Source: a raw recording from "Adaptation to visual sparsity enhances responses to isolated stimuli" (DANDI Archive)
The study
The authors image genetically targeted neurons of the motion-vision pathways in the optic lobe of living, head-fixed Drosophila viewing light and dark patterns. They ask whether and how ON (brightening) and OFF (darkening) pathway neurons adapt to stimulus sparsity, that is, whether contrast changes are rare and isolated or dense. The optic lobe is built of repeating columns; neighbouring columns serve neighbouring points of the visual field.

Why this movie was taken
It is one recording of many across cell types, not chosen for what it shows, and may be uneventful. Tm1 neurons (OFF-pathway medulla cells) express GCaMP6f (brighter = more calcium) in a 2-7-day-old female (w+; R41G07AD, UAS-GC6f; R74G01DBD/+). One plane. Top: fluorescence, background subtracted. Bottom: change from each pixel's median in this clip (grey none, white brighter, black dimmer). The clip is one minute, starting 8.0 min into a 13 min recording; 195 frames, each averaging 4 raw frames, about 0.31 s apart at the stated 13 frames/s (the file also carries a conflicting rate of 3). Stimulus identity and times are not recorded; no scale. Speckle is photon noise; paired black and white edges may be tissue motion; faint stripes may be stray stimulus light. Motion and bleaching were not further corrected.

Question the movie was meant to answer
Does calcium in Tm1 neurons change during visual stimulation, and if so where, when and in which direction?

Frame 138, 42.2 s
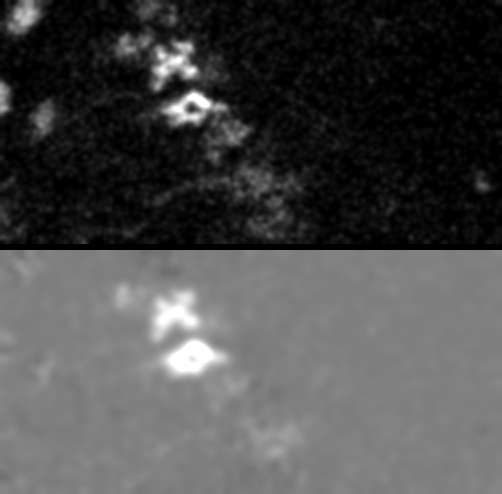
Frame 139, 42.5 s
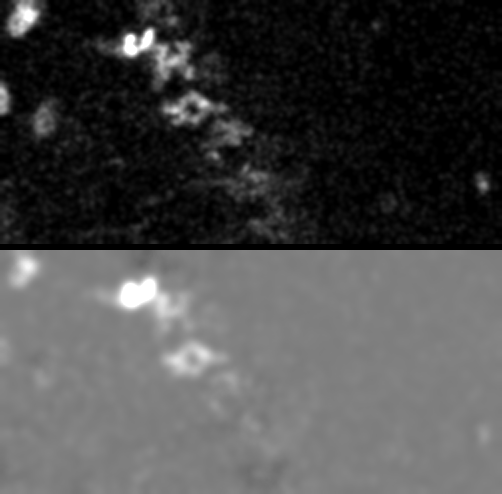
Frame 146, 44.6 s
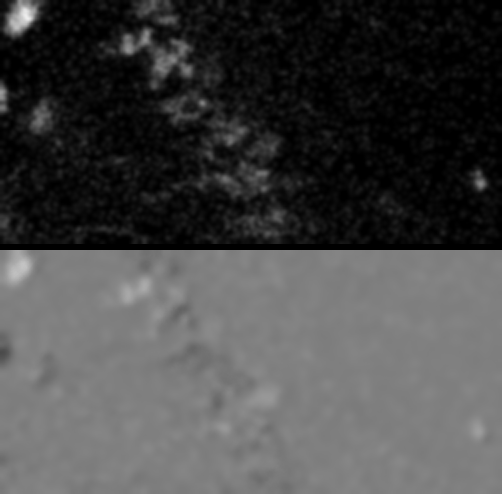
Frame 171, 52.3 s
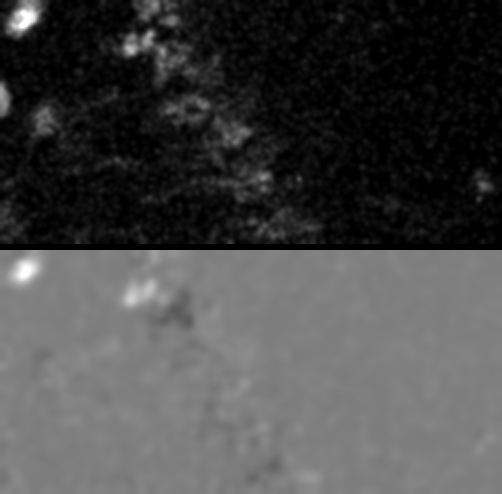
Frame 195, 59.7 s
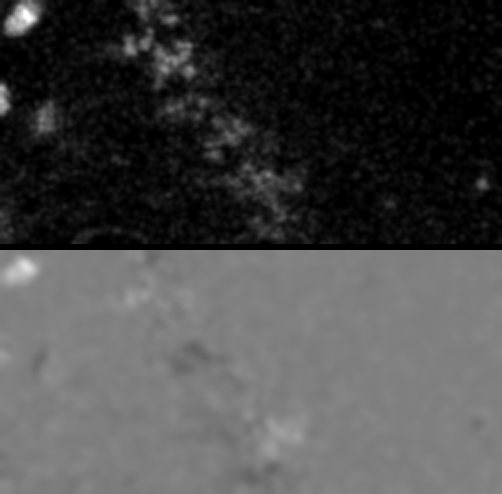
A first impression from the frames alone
A presumed Tm1 soma holds calcium for seconds while its arbor signals in sub-second transients. Seen: the profile brightens with the second arbor at 42.5-42.8 s, steps up again around 45.2 and 51.4 s, and is still raised at 47.7 and 49.2 s when the arbor is at or below its median. Arbor transients clear in about a second or less. Other compact profiles do not share the elevation. Known: a low surface-to-volume ratio slows clearance. Inference: the soma may integrate recent column activity, a slow record that could bear on adaptation or activity-dependent signalling. Caveat: the profile sat below its median for much of the early clip, and a crescent-shaped excess at 49.8 s shows some displacement, so slow drift could carry part of the step.

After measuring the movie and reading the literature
One fly cell body stays bright after activity
In one minute of one fly, a compact spot that is probably the cell body of a visual neuron brightened with one strong burst in a nearby arbor and stayed raised for seconds, but it did not do so reliably after weaker bursts, and other such spots did not show it.

A Tm1 neuron has its cell body in the rind outside the medulla, joined by a thin process to its arbor (established knowledge). The first reader noticed one compact profile that stayed bright after the arbor it seemed to belong to went quiet. For one strong burst the pixels bear this out. Around 42.5 s the second arbor flared more than threefold and the profile rose in the same frames. The arbor fell with a time constant near 0.6 s, the profile in roughly 5-9 s. While the arbor rested at 47.4-50.2 s, the profile stood about 100 units above its earlier 311. In-plane movement does not explain it, because the total light in the profile's box rose by a third. A change of focus cannot be excluded in a single plane without a structural marker.

But the hold is not a rule. Among 22 arbor events that could be scored, the profile stayed raised after 7 and was lowered after 6, as at random times (6.3 expected, p 0.44), and bigger events did not leave bigger holds. Leaky-integral models fail from one part of the clip to the other, and another arbor fits the whole clip just as well. The profile was also climbing before the burst, and later arbor events help to sustain the plateau.

What does hold is the pairing. Quick increments of the profile follow the second arbor before and after the burst. It is the only one of 35 profile-arbor pairs with z above 4, and it survives removal of all other arbors (z 5.1 and 3.5). A faint process lying towards the profile behaves alike. I infer that the profile is that cell's body, though the process was not traced to the end.

Only 1 of 5 compact profiles in this clip shows the plateau. In the Tm3 movie, 0 of 2 soma-like profiles did: they decayed with constants of 0.9 and 1.4 s, against 0.5-0.8 s in arbors, the modest slowing I would expect of a larger compartment. The other movies gave no measured cell body.

The record and abstract do not mention cell bodies; the paper could not be found. Somatic calcium outlasting a stimulus is already reported in fly Kenyon cells and proposed as a sensory memory. What remains is one unreplicated example in a visual neuron. Mechanism and any link to adaptation are untested. The full 13 minutes with stimulus times, several planes and a structural marker would separate clearance from focus.

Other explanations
1) Focus change adds a maintained offset to S1 on top of true fast coupling (about 25% as main cause of the plateau). For: failed event repeat, failed models, earlier slow climb, 1.6 px centre shift, smaller half-maximum area. Against: onset in the same frames as the A2 burst; S2 and S5 do not step. In-plane movement alone is disfavoured: flux rises 33% and shift models predict no step. Axial change was not testable, and S1 is cut by the field edge.
2) Repeated A2 activity maintains S1 with only modestly slow clearance (contributor, near certain). For: A2 peaks of 320, 396 and 297 at 44.3-46.5 s and 320 at 51.4 s, each with S1 at or near a local maximum. Against as the whole account: S1 about 100 units up while A2 is quiet at 47.4-50.2 s.
3) S1 is another cell or compartment sharing A2's visual point, or driven by several columns (about 15%). For: A3 and A4 fire just before the burst; after it A6 also couples weakly (z 2.9). Against: the A2 coupling survives removal of the other arbors.
4) Store release or plateau potential (about 5%): nothing here tests it.
5) Optical spill from A2: unlikely; dark tissue lies between and S1 stays raised when A2 is quiet.
6) Processing: averaging 4 raw frames (0.31 s) cannot make a plateau of seconds, and the median subtraction does not affect the top panel used here. The one-minute excerpt, starting at 8 min, can make a single chance coincidence of burst and slow drift look like a rule, and hides S1's earlier and later level. The single optical plane, not a projection, leaves focus open.

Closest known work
Nearest, PMC5960692 (opened, passages read): Drosophila Kenyon cells, GCaMP. Prolonged stimulus-outlasting responses are significantly more frequent in somata than dendrites (p=0.033), and somata carry odour identity for seconds. Same: fly neuron, somatic calcium outlasting activity for seconds, proposed memory role. Differs: olfactory, 10 s known stimuli, many cells and flies. Left as new here: only a single possible example in a medulla visual neuron, beside a simultaneously imaged arbor.
PMC8371135 (opened, passages read): GCaMP6f in Tm1, Tm2, Tm4 and Tm9 recorded at axon terminals. Same cell type and indicator; no somatic kinetics in the passages found.
PMC8390926 (opened, passages read): fly nociceptor GCaMP6f in soma, axon and dendrite; compartments differ according to the stimulus. No matching soma-hold result in those passages.
PMC9795003 (not opened; abstract seen): cultured hippocampal neurons, calcium develops faster in dendrites than elsewhere. Same general kind, different cell.

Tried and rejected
In-plane movement as the cause: whole-field and local models predict 308 and 317 against the observed 426-429; flux rises 33%. Field-wide brightening: other profiles do not step together. Leaky integration of A2 as a predictive model: fails across halves, and A4 fits equally. A2 events as reliable triggers of a hold: 7 of 22, chance 6.3. Event-triggered averages after the largest arbor peaks, big burst left out: A1 and A4 (about +20) exceed A2 (+10.6). Generality: S2, S3, S4 have autocorrelation half-times of 0.3-1.2 s and S5 1.5 s, against 6.8 s for S1 and 0.3-0.6 s for arbors; S1's value comes largely from the step and drift (lag-10 correlation 0.66 in the whole clip, 0.30 before the burst, when S5 had 0.29). S4 lies on the opposite side of the arbors and may be a terminal, not a soma.

